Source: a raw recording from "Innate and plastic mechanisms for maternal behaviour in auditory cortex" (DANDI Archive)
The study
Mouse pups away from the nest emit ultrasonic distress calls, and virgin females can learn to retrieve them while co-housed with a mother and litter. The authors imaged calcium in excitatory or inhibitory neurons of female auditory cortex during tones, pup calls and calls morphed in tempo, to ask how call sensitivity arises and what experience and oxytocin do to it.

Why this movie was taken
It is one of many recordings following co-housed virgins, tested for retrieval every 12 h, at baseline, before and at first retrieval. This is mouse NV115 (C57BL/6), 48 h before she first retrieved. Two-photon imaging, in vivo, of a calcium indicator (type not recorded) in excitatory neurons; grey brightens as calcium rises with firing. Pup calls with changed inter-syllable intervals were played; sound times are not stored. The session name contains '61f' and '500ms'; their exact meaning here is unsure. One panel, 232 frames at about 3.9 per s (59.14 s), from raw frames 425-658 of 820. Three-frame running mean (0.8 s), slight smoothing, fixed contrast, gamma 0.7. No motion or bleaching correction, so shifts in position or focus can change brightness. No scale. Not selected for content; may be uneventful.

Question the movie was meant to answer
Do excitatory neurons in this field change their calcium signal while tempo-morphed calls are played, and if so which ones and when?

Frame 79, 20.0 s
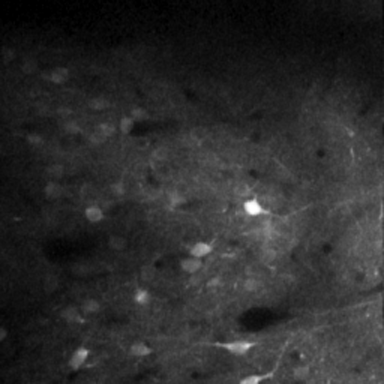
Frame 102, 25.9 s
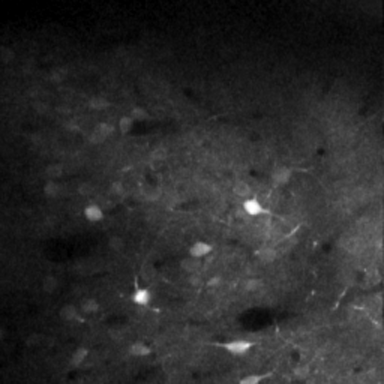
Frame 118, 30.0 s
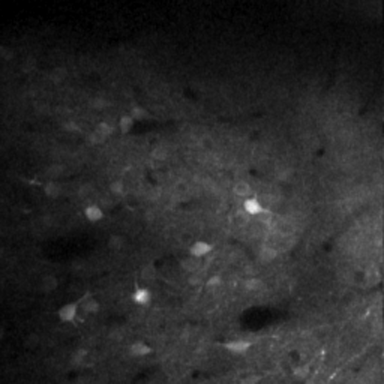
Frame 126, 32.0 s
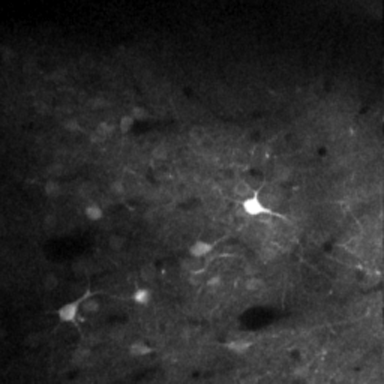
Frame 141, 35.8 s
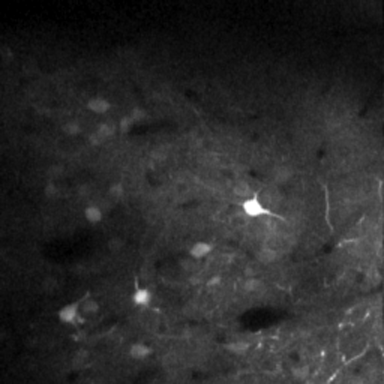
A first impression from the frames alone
Tissue slips recur roughly every 8 to 11 s and each is followed by new firing in a different subset of neurons. Seen in the notes and frames: five sideways slips at fairly even spacing. The elongated edge soma rises from 17.6 s, the touching-pair neuron near 27 s, the spindle-shaped neuron after 36.4 s, four somata at 47.4-49.2 s, and the brightest neuron with the neuropil from 55.8 s. Known: sounds can make mice move, and movement and arousal alter auditory cortex firing. Inference: the slips could be an indirect marker of sound trials or of spontaneous movement bouts, which would partly replace the missing sound times. Firing is frequent in this field, so coincidence is a serious alternative, and the surges at 13 and 31 s have no slip.

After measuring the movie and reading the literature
Tissue slips are real; firing link unproven
The picture of the mouse's auditory cortex does jolt briefly at least five times in a minute, but nerve cells start firing so often in this field that firing after a jolt (9 of 40 onsets) is no more common than after random moments (9.5 expected).

First, what could not be done: the registration over all 820 frames, and the comparison with a stimulus log or a video of the mouse. Only 232 frames are supplied, and sound times are not stored. Any link between slips and sound, and the cause of the slips, are untested.

The tissue slips are there. All five listed slips (starting 16.6, 26.4, 35.6, 46.9 and 54.5 s) show the same direction of vertical shift in four of four separate image blocks. My first quadrant check used overlapping regions and overstated the agreement. A sixth event at 13.8 s is as large, but runs the other way, differs between blocks and coincides with a drop in image match; it may be a focus change or brightness, so I no longer call it a clear missed slip. The five are fairly evenly spaced (CV 0.16, p=0.004), but the set was picked after viewing; adding other events loosens it to about 0.4 (p 0.01-0.03). Neither other movie of this mouse repeats the spacing.

The named neurons brighten when stated, although one starts too close to its slip to order. What is not shown is that slips matter. Nine of 40 soma onsets follow the five slips within 3 s against 9.5 expected, and 90% of all 3-s windows contain an onset. Rising cells per slip (4, 1, 4, 7, 5 of 17) fit chance at 3.6 (p=0.24), and the changing subset is what random moments also give. Over six movies, 113 of 429 onsets follow slips against 103.1 +/- 10.8 expected (p=0.20), with a similar excess before slips.

Some measurements lean the other way. A looser detector gives 44 of 147 against 35.0 (p=0.053), one movie of the same mouse gives p=0.06, and neuropil follows motion in 1 of 6 movies, EV84. The test would detect about two added onsets per slip but not one. A weak effect therefore stays possible, at about 17%; coincidence is about 75%.

Processing matters little for the slips and more for their order and spacing: three-frame averaging blurs times by about 0.26 s, and a 59-s excerpt leaves five events.

The nearest known work that I opened, PMC13326863, measured brief twitches directly and found 399 of 6,359 auditory cortex neurons modulated by spontaneous ones. Only the slip-as-sound-marker idea would be new, and nothing here supports it beyond an even spacing in one clip. The source paper could not be opened, so its Methods are unchecked.

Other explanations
(1) Weak movement- or arousal-linked modulation of a few cells: about 17%. For: known in auditory cortex; near misses at p 0.053 and 0.06; EV84 neuropil. Against: 0 of 9 detector settings and 0 of 5 other movies reach p<0.05; pooled p=0.20, with a similar excess before slips.
(2) Slips mark sound trials about every 10 s: about 5%. For: the five share a direction in y and CV 0.16, p=0.004; phase R 0.79-0.90 at periods of 9.5-10.24 s. Against: set and period were chosen from the same data; R 0.66-0.74 with the 13.6 s event and 0.41-0.57 with the minor ones; 0 of 2 other NV115 movies share the spacing. Cannot be tested without sound times.
(3) Motion or focus change fakes the onsets: about 3% as the main cause. Against: aligned image match at the five slips is 0.838-0.876, above the 5th percentile; named rises are long and local. For: weak cells 8 and 16 show slip-locked jumps and are counted as risers at some slips; the loose detector may count such jumps.

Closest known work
PMC13326863 (opened): Zimmer-Harwood 2026. Nearest. Brief spontaneous or sound-triggered whisking with whole-body twitches modulates a subset of mouse auditory cortex neurons (399 of 6,359, 6.3%, for spontaneous events). Same: two-photon imaging in auditory cortex, brief movement, small subset. Differs: whiskers, pupil, wheel and sound times were measured; here only image displacement, five or six events, no detectable link. Nothing is left as new except the untested idea of using slips as a sound marker.
PMC9905016 (opened): Bimbard 2023. Small sound-evoked body movements predict sound-evoked activity in visual cortex. Same: sounds cause movement that matters for cortex. Differs: visual cortex, filmed body.
PMC8387235 (opened at keyword passages only): cites the source paper; nothing on slips.
PMC10499203, PMC8058405 (not opened, abstracts): locomotion alters auditory cortex. Differs: running.

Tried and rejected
Slip thresholds of 2-6 MAD (3 to 10 events). Start and peak times; windows 0-3, 0.5-3 and -3-0 s; 17 somata and all 45 spots. In the all-spot test of this movie, 26 onsets follow slips against 24.1 (p=0.42) and 29 precede them against 22.9 (p=0.14). Onset thresholds k=4-12 and nine gradual-rise settings. Step test and subset overlap. Neuropil cross-correlation: largest value in this movie r 0.30 at -3.3 s, neuropil before the slip, p=0.08. Periods of 9.5-12.8 s. Spike-in control. Overlapping quadrants replaced by separate blocks, which lowered the agreement and weakened my earlier claim that 13.8 s is a clear missed slip. Two failed runs: a check (software argument) and a check (no output; rerun as 29 and 30).
PROCESSING. The 3-frame mean blurs every slip and onset by about +/-0.26 s, so the order of near-simultaneous events is not reliable; it does not create block-wide motion or evenly spaced slips. The 59-s excerpt out of 820 frames can make spacing look regular by chance and limits the test to five events. The fixed contrast clips the brightest soma, which can hide onsets.

